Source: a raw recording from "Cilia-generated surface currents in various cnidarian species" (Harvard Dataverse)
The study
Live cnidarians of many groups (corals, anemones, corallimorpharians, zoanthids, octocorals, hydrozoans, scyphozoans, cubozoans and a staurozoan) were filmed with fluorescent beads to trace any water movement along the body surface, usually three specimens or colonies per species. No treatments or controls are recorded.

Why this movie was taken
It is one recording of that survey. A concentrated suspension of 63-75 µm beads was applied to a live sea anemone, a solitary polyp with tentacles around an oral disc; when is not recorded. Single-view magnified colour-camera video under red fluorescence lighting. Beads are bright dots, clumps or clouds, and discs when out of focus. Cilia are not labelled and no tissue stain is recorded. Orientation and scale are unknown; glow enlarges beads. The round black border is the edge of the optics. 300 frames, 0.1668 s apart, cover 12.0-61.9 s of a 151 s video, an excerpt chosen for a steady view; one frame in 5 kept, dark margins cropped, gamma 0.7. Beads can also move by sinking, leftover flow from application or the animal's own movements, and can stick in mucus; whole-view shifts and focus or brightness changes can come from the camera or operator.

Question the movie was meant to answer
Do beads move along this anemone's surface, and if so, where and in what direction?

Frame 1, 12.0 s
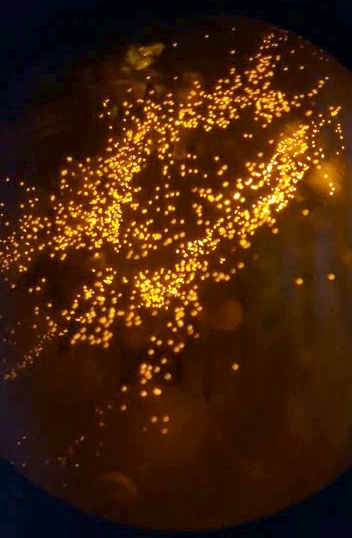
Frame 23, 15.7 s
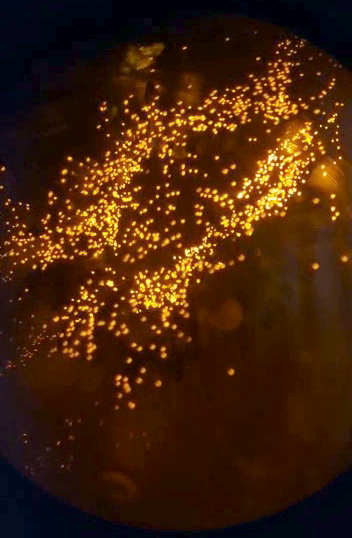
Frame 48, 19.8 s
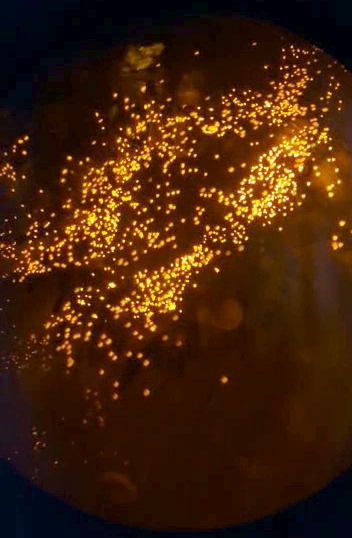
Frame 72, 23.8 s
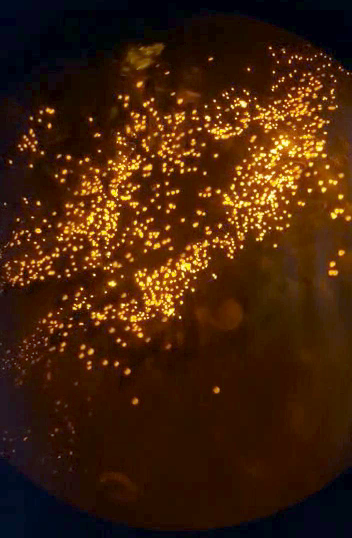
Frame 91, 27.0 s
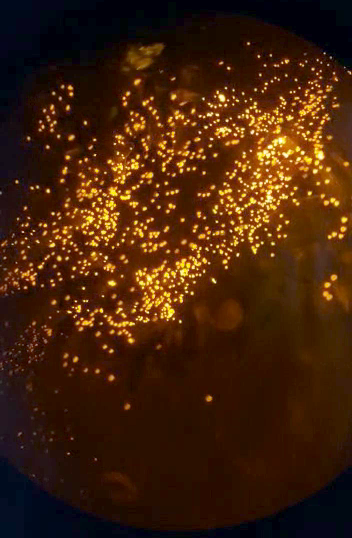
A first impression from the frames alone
The same water goes out and returns in a loop far larger than a cilia layer. Seen: beads leave the lower flank, at least one followed bead reverses at about 20 s, and a widening train of small dim beads crosses back under the outgoing ones at near-steady speed to the end. The trains cross in projection without mixing, so they probably lie at different depths. Inference: this is a tilted or vertical circulation cell. Cilia could pump it, but a loop this large could also come from bead application, sinking beads or heating by the lamp. The persistence of this arm is the unexplained part.

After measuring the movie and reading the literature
Beads circle in the water beyond the anemone
In one movie, beads in the water beside a sea anemone drift out, turn and sweep back, moving faster far from the animal than beside it, which looks more like movement of the whole dish of water than pumping by its skin, although no empty dish was filmed to prove it.

No empty dish, dead polyp, blocked cilia or second view exists in this archive, so what drives the water here is inferred, not shown. One movie shows the loop; the one independent movie I could open shows drift but not this loop (0 of 1).

What is seen. Beads spread off the animal to the left, and later a widening train crosses below from left to right (11 rightward tracks at first, over 100 at the end). Two cleanly isolated beads turn in the far water and cross the whole view. Opposite-moving beads share up to 16 small boxes near the left edge, so two depths are likely there.

What does not hold. The claim that the same water leaves the flank and joins the lower train rests on tracks through crowded bands: only 6 of 35 reversers are isolated at their turn and none throughout. One bead, 3636, appears to make the full trip but passes close neighbours. More outflow tracks leave the view than turn (56 against 22). The return is not steady: one place carried beads outward for about 20 s, then inward at speeds rising to 12.6 and falling to 8.9 px/s. Dimness mostly follows place.

Why the animal's cilia are unlikely. In the last third, 55 of 74 far tracks exceed 6 px/s, against 4 of 996 on or beside the polyp. Cilia should drive the fastest flow near themselves. Many near beads may be stuck, which weakens this contrast, and it is weaker early in the movie. The source paper scores Anemonia as having no surface-associated flow. Its animals lay under 1-2 cm of water with beads pipetted just above; by my estimate leftover motion lasts 40-160 s there. Against that alone, the authors waited for the water to settle and the return sped up, so convection or spreading of the bead suspension is as open. Slow tentacle stirring was not testable with my crop.

The sister files carry a caution: 'specimen #3' is specimen #1 at 3.5x speed. In it the fast far-water tracks go right in 19 of 20 cases early and left in 14 of 16 late, though the count including slow creep does not switch.

Could the data handling produce this? Projection can make separate layers look like one loop, and the 50 s excerpt can make changing flow look persistent. Neither creates the moving beads. I give 72% to dish-water motion not driven by the animal. For this movie only, bead movement off the surface should not be read as the anemone's own current.

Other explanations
1. Cilia of the polyp pump a steady cell, about 8%. For: outflow starts at the bead bands and speeds up outward (2.0 to 6.0 px/s). Against: 4 of 996 near tracks against 55 of 74 far tracks exceed 6 px/s; unsteady direction; the paper reports no surface flow.
2. Slow tentacle or body movement stirs the water, about 15%. For: the disc image shifts up to 6 px while the rim is still, and tentacles change. My test was uninformative: motion energy in the tentacle crop is contaminated by passing beads (9.7 falling to 1.0), so its negative correlation with return speed (r -0.36 to -0.84) does not count for or against. Untested.
3. Pure leftover application flow: part of the best explanation. Spin-down time allows it; the rising return speed argues against it alone.
4. Thermal or evaporative convection: part of the best explanation. Fits late flow at about 9 px/s in specimen #1; untested.
5. Pure sinking: under 3% alone; it cannot give opposite directions and curved returns.
6. Camera movement: under 1%; rim fixed. Tracking swaps: could explain some of the 29 of 35 reversers not isolated at the turn, but not beads 3639 and 3674 or the train in raw crops.
7. Reflections: under 2%; 3639 and 3674 are single beads followed across the view.

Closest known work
Nearest: PMC13111671 (opened), same archive; scores Anemonia as without surface flow. Left as new: only that one Anemonia clip has an unsteady far-field return flow, probably experimental.
PMC13319206 (opened, passages): black coral ciliary vortices, about 0.28 mm in the smaller-polyped species, fastest close to the tissue. Differs: here fastest far from the animal, and most of the view wide (at least about 5 mm if a bead is no wider than its 3.6 px image; inference).
PMC7200650 (opened, passages): coral ciliary vortices of 200-500 um, absent with cilia arrested. Differs in size, and that control is missing here.
PMC5510807 (abstract only, not opened): beads above airway cilia, a method parallel.

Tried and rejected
Camera drift: rim fixed within 0.1 px. All 35 reversers as proof: rejected, only 6 isolated at the turn. Brightness as depth marker: rejected, mostly follows place. Width as depth marker: same in both arms, wider at far right. Specimen #3 as replicate: rejected, a 3.5x copy of #1. Times first read from that copy were corrected to the #1 clock, where it runs from 4.0 to 155.8 s. Tentacle-motion test: uninformative, beads cross the crop. Scale: only a bound, at least about 19 um/px; one archived file is sped up, so true time in the others is also unsure. A first script failed on a missing module; one read_paper call used a wrong id and gave nothing. Searches for anemone recirculation and dish convection gave no direct match.

